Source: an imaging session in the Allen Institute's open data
# In one mouse, VIP interneurons in area RL break ranks with those in three other visual areas

VIP interneurons are often treated as a single broadcast channel: the animal becomes alert, they fire, and the cortex is released from inhibition. In this mouse that description held for most cells while it ran. But it ran for only 4% of the session, and while it sat still the VIP cells of four visual areas, recorded together, went separate ways.

A screen full of moving dots excited nearly every VIP cell in the primary visual cortex (V1) and in the lateromedial (LM) and posteromedial (PM) areas. Cells in the rostrolateral area (RL) became active when a small patch of dots took its place, and this response faded to almost nothing over 50 minutes. When the mouse twitched, PM cells fired as the movement began, while RL cells went quiet for two seconds. The most distinctive RL cells stood apart even during running. The direction of wide-field motion that most roused the mouse was the opposite of the one its V1 and LM cells preferred.

## The cells and the experiment

VIP cells, named for the vasoactive intestinal peptide they contain, are inhibitory neurons concentrated in the upper cortical layers. Other work has established that they inhibit somatostatin interneurons, which in turn inhibit pyramidal cells. VIP activity can therefore open a gate for excitation. Somatostatin cells also inhibit VIP cells, so a stimulus can tip the pair either way. Only VIP cells were visible here, and every statement about their partners is an inference.

The mouse, a six-month-old male, sat head-fixed on a wheel with no task, in a session of the Allen Institute's OpenScope programme. Its VIP cells carried the calcium indicator GCaMP6f and were imaged about nine times a second at two depths per area, between 113 and 235 micrometres. There were 71 distinct, active cell bodies: 21 in V1, 18 in PM, 19 in LM and 13 in RL. Activity is given as percent change in fluorescence (ΔF/F), and ± marks a standard error across trials. Dot responses come from trials with the wheel still, unless stated otherwise.

The session began with small gratings to map receptive fields, 80 large drifting gratings, and two minutes each of grey and black screen. Then came 2,024 one-second displays of bright dots on black, half a second apart and in random order. Four in five filled the screen, usually with a small central patch moving in a different direction. One in five showed the small patch alone. The share of dots moving together, called coherence, was 60 or 100%, and occasionally zero. Directions are named on the assumption of the Institute's usual screen layout.

## Wide-field dots excite the VIP cells that large gratings do not

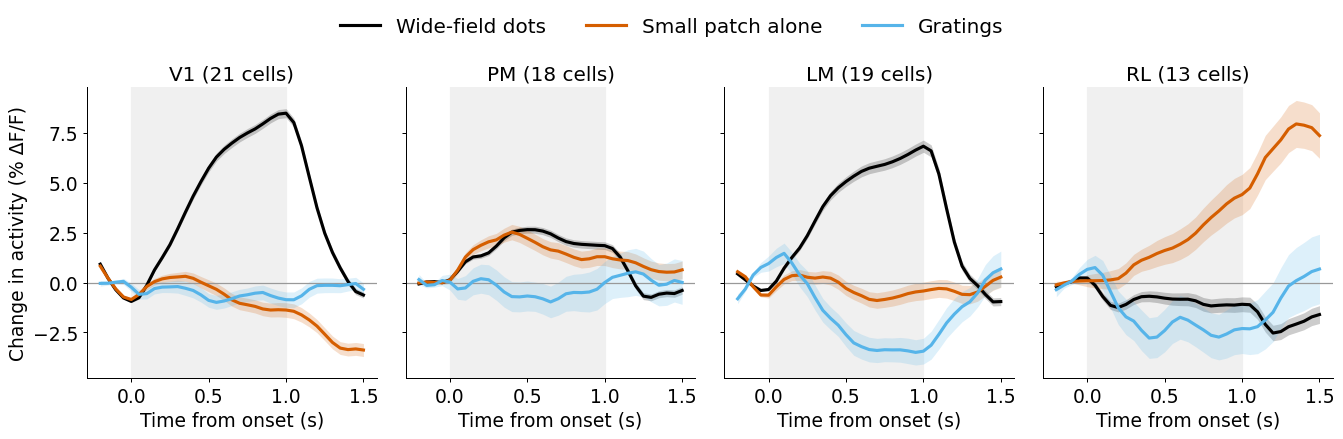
The figure shows each area's average response, with the stimulus period in grey. Wide-field dots excited 54 of the 58 cells in V1, PM and LM and suppressed none. The mean rise was 6.5% in V1, 5.4% in LM and 2.2% in PM. In V1 and LM, activity built throughout the second and dropped promptly when the dots vanished. PM cells answered the small patch almost as well as the whole screen. The flat patch responses of V1 and LM partly reflect decay from the previous display, since a second lone patch in a row raised both by about 4%.

RL was the exception: wide-field dots excited three of its 13 cells and suppressed six. Its average fell only when the previous display had been a lone patch.

High-contrast gratings pushed the other way. Activity dipped in 59 of the 71 cells, although with so few trials the dip was individually reliable in only six. It was deepest in LM, at 2.8%. A single cell, in PM, was clearly excited.

Suppression of V1 VIP cells by strong gratings, and excitation by faint ones, is known (Millman and colleagues, 2020, PMC7591255). In this respect dots on black resemble a faint grating. They may supply excitation without recruiting enough somatostatin cells to shut the VIP cells down. The two stimuli also differed in brightness and came at different times, so pattern need not be the whole explanation.

## RL cells climb when the wide field is missing

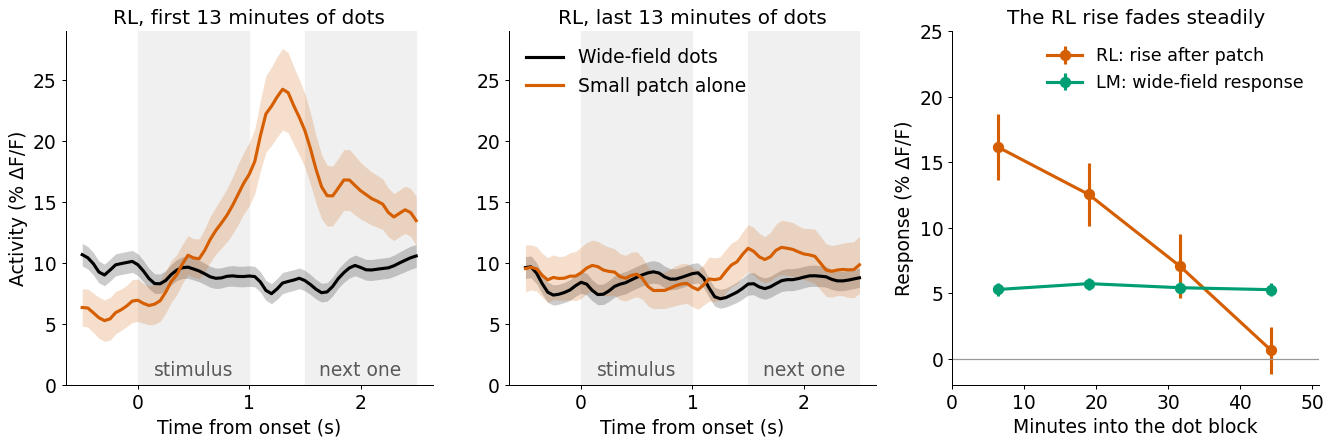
When the small patch appeared alone after a wide-field display, RL cells began a slow climb. They kept climbing after the patch had gone and peaked about a third of a second into the blank. At that stage their activity stood 9.3 ± 1.2% above its starting level, against a fall of 0.4% after wide-field dots. Eleven of the 13 RL cells rose in this way, compared with three of the 58 cells elsewhere.

If a second lone patch followed, RL stayed high, at about 18 to 19%. If the wide field returned, activity dropped from 17% to 13% within a fifth of a second and to about 9% within a second. The climb showed no reliable dependence on the direction of the patch, and it occurred with incoherent dots too.

The smooth average is made of occasional large bursts. RL activity jumped by more than 20% on about one patch trial in five, against one wide-field trial in twenty. Alertness mattered: the climb averaged 15% when the pupil started out large and 5% when it started small. It was absent on trials when the mouse was moving. The pupil also widened on these darker trials, but the amount of widening did not predict the climb (correlation 0.03).

One plausible mechanism is release from inhibition. Wide-field motion may hold RL's VIP cells down through somatostatin cells, and a long enough gap would let them escape. Similar ramps occur when a familiar image is omitted from a regular sequence (Garrett and colleagues, 2020, PMC7043888). There were no fully blank trials here, however, and RL's receptive fields lay near the patch. VIP cells are known to favour small stimuli (Dipoppa and colleagues, 2018, PMC5946730), so a slow response to the patch itself remains possible.

## The RL climb disappears within the hour

The right-hand panel above follows the climb through the four quarters of the dot block. It measured 16.2, 12.5, 7.1 and finally 0.7%. Large bursts followed 34% of lone patches in the first quarter and 8% in the last. Small VIP processes in the same field lost the response on the same schedule. Over that period the LM response to wide-field dots stayed at 5.3 to 5.7%, and the V1 response slipped only from 7.1 to 5.5%.

Drowsiness is a poor explanation, because the pupil was as large before late patches as before early ones and widened just as much. Some optical drift did occur. RL cells dimmed by 16% on average, and their activity during the scarce running bouts fell from 55 to 33%. But the three cells that grew brighter lost most of their climb too. RL's ongoing fluctuations at rest were as large at the end as at the start, and it still responded fully to twitches. The cells remained active and stopped responding to this particular event.

That trend runs against the omission ramps of Garrett and colleagues, which appeared with familiar images and hardly at all with new ones. It looks more like habituation to an event that was new at first and had happened nearly 400 times by the end. Slow adaptation to the change in light level could produce the same decline. One session cannot separate the two, but it does show that the first and last quarter of an hour would give different answers about what RL's VIP cells do.

## A twitch excites PM and quiets RL

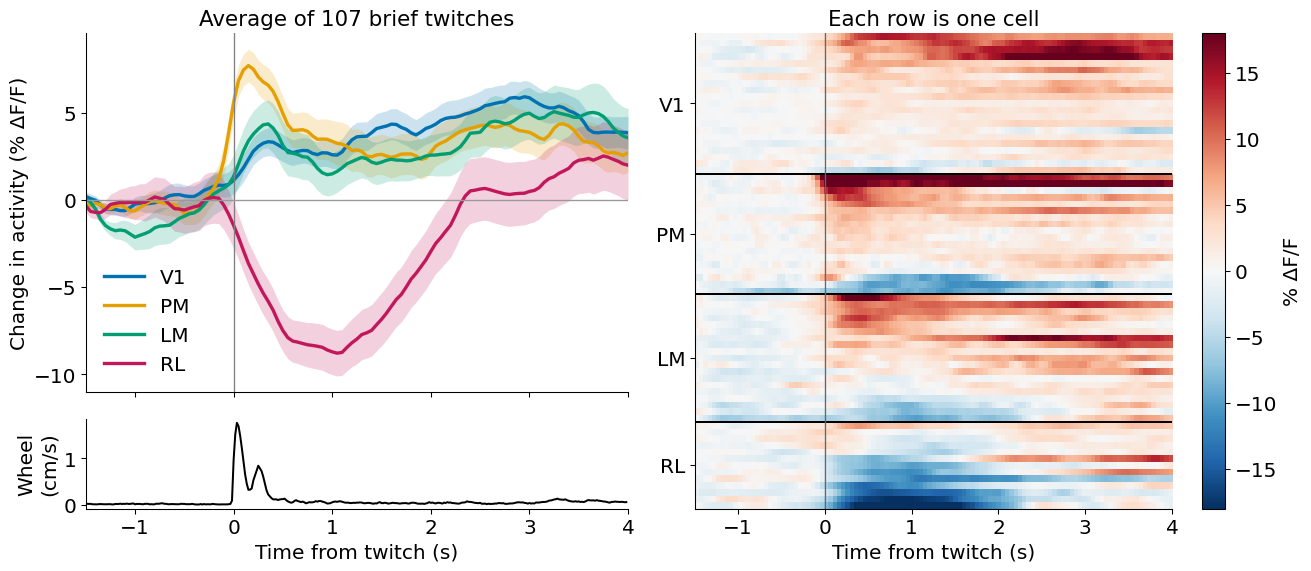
The resting mouse made 107 isolated twitches, each rocking the wheel by a few millimetres for about a quarter of a second. The pupil then widened by roughly a fifth, so these were small arousals.

PM cells responded early and most strongly. Twelve of 18 were excited, and the area's average peaked at 7.7%, although one cell supplied a third of that and the typical cell rose by about 4%. The average was already halfway to its peak about 40 milliseconds before the wheel moved. V1 reached its halfway point about 0.14 seconds later, while LM was not reliably behind PM. Given the imaging rate, and since muscles act before a wheel turns, PM is best described as firing with the start of the movement. No cell gave reliable warning a few tenths of a second ahead.

RL cells did the reverse. Their activity fell by 8.1% around one second after the twitch and took just over two seconds to recover. All ten cells in the upper RL plane fell, seven RL cells were individually reliable, and the drop was just as large before any dots had been shown. The three deeper cells showed no drop as a group. A few cells in PM and LM were also suppressed, so the behaviour is concentrated in RL without being unique to it.

Movement of the brain under the microscope is an unlikely cause. The drop far outlasted the twitch and was more than ten times larger in the cells than in the surrounding tissue. Bright but inactive specks in the same field did not dim.

RL also kept its own time between twitches. During the dots, with the average stimulus response set aside, the moment-to-moment activity of V1, PM and LM was correlated at 0.45 to 0.54. RL's correlation with those areas was only 0.12 to 0.27, although its cells were the most tightly coupled to one another. The separation was milder during receptive-field mapping and on the grey screen, at about 0.35 to 0.5 for RL against 0.6 to 0.7 among the others.

RL is known to process whisker signals as well as vision (PMC12436497). One guess is that a twitch brings a burst of touch or motor input that recruits local inhibition there and briefly overrides the general arousal signal. Whisker movements were not measured.

## V1 and LM favour front-to-back motion, and LM needs coherence

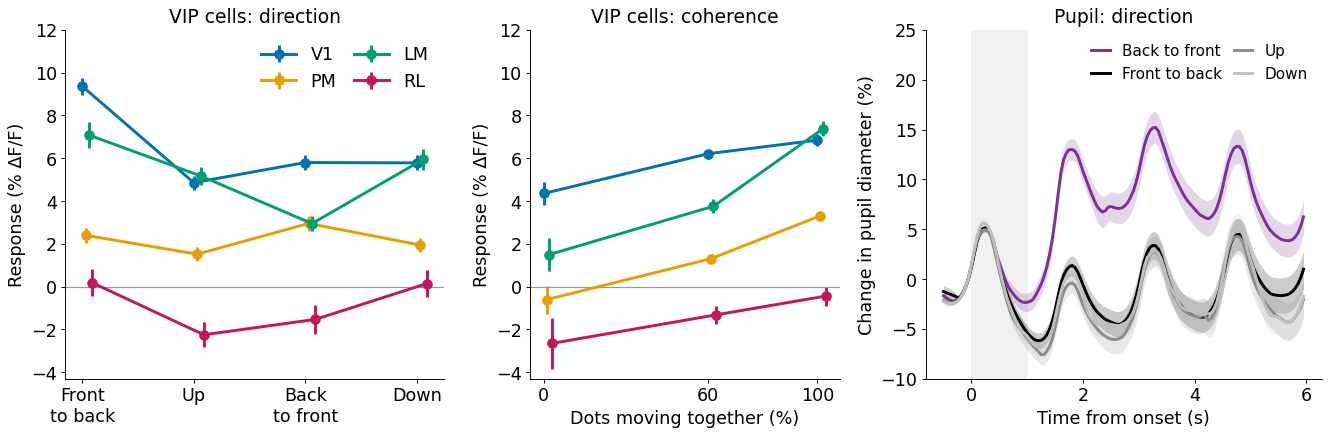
Dots flowing from front to back, as the world does when a mouse walks forward, drove V1 cells by 9.4%. The opposite direction gave 5.8%. In LM the figures were 7.1 and 2.9% (left panel). Of the 24 cells in these two areas that distinguished the two directions, 22 preferred front-to-back. The bias was widespread in LM, whereas three strongly selective cells supplied about nine tenths of it in V1. PM leaned the other way, with nine of 14 preferring back-to-front, although its area average was nearly balanced.

These preferences were stable between the two halves of the block (correlation 0.86 across cells). The 71 cells together identified which of four fully coherent directions had been shown on 63% of held-out trials, where chance is 25%. The eye drifted slightly with the dots, but at least three quarters of the V1 and LM bias remained after allowing for that.

Millman and colleagues found a front-to-back bias in V1 VIP cells using faint gratings, and it was weak in stationary mice. Here it appears with dots, extends to LM, and is clear without locomotion. It is therefore probably built into the visual input these cells receive.

Coherence separated V1 from LM and PM (middle panel). At 0, 60 and 100% coherence, V1 cells responded with 4.4, 6.2 and 6.8%, so disordered motion already gave about two thirds of their full response. LM cells responded with 1.5, 3.8 and 7.4%, and PM cells with −0.6, 1.3 and 3.3%. The last step strengthened the response in 15 of 19 LM cells, 10 of 18 PM cells and 7 of 21 V1 cells. The screen delivered essentially the same light at each coherence.

Cells that pool similarly tuned inputs over a larger part of the visual field would behave as the LM and PM cells did. A broader survey of mouse visual cortex ranked PM high for coherent motion but LM low, and found that sensitivity also varies with position in the visual field (Sit and Goard, 2020, PMC7366664). The strong LM result could therefore belong to VIP cells or to this particular spot in LM.

## Back-to-front motion rouses the mouse

The animal's own bias ran against that of V1 and LM. Shortly after fully coherent back-to-front motion ended, its pupil had widened by about 10%, whereas after the other three main directions it had narrowed by about 2% (right panel, where the ripples are light reflexes to successive displays). The gap was still about 8 percentage points five seconds after onset. It appeared in every quarter of the block and on trials with the wheel still, and it shrank to 4 points at 60% coherence. A resting mouse began to move after 16% of fully coherent back-to-front displays and after 4% of the others.

General arousal therefore cannot explain the direction preference in V1 and LM, since the most arousing direction was the weakest one for LM. It may well explain the opposite preference in PM. The more a PM cell fired at a twitch, the more it favoured back-to-front motion (rank correlation 0.89). Many twitches followed that very motion, but the relation survived, at 0.68, when only twitches from before the dot block and only trials with a motionless wheel were compared. Outside PM it was weak. RL cells dipped by 4.5% after back-to-front motion, against 0.5% after other directions, much as they did after a twitch.

A plausible reading is that VIP cells mix two inputs in different proportions. One is visual and favours the flow that forward walking produces. The other is an alerting or motor signal, which back-to-front flow tends to trigger. Why that flow is alerting is a guess: it may resemble slipping backwards, or something overtaking from behind. Brainstem nuclei that stabilise gaze are known to prefer this direction (PMC10733370), but nothing here shows that they are involved.

## Conflicting motion adds almost nothing

If VIP cells flagged a small object moving against its background, a patch that disagreed with the surrounding dots should have boosted them. At most one of the 71 cells responded more to such conflict than to uniform motion, and only by about 1%. V1 gave 6.4% with conflict and 6.3% without. LM leaned the other way, at 5.1 against 6.7%, though not reliably.

The test is limited by where the cells were looking. Among the roughly half of cells that could be mapped, V1 receptive fields clustered some 20 to 30 degrees from the centre of the patch, and those of the other areas about 15 to 25 degrees from it. These cells mostly saw the background. The result argues against a conflict signal spread across whole areas, but leaves open a local one in cells centred on the patch.

## Running recruits all four areas but divides RL

Running raised activity in 62 of the 71 cells, including eight in RL. Area averages went from 5 to 11% at rest to 34 to 50% during running, far exceeding the average visual responses. The response to dots also doubled in V1 and roughly tripled in LM. Excitation of VIP cells by locomotion is well established and is generally attributed to neuromodulators such as acetylcholine.

RL's average hides a split. The five cells that climbed most after a lone patch were also strongly quieted by twitches, falling by 16% against 5% in the other eight. As a group they gained nothing from running, averaging 15% at rest and 12% on the move, while the other eight went from 9 to 74%. Across the 13 cells, the larger the climb, the smaller the rise with running (rank correlation −0.82). Neighbouring VIP cells may thus differ in the balance of excitation and inhibition that movement brings them.

The changes between blocks were each seen only once. When the screen went black, the pupil tripled in width and the population rose from 3 to 19% for about eight seconds. Activity then sank below its usual baseline for some 20 seconds while the pupil, despite the darkness, shrank most of the way back, as if the mouse were dozing. It then roused and ran in bouts, and activity averaged 33% for the remaining 80 seconds of darkness.

The first dots after the dark period set off the largest population peak of the session, 106%. The surge began with the dots and peaked as the mouse started to move, about two seconds later. The same five RL cells largely stayed out of it.

In this animal, then, strong arousal recruited most VIP cells in every area, while in quiet wakefulness the areas differed. If VIP cells open a gate for pyramidal cells, that gate opened for forward flow in V1 and LM, at the start of a movement in PM, and, in RL, when the wide field gave way to a lone patch early in the dot block. Each area was sampled at one site in one mouse, and the RL result rests mainly on ten neighbouring cells, so other animals must show whether these differences belong to the areas themselves.

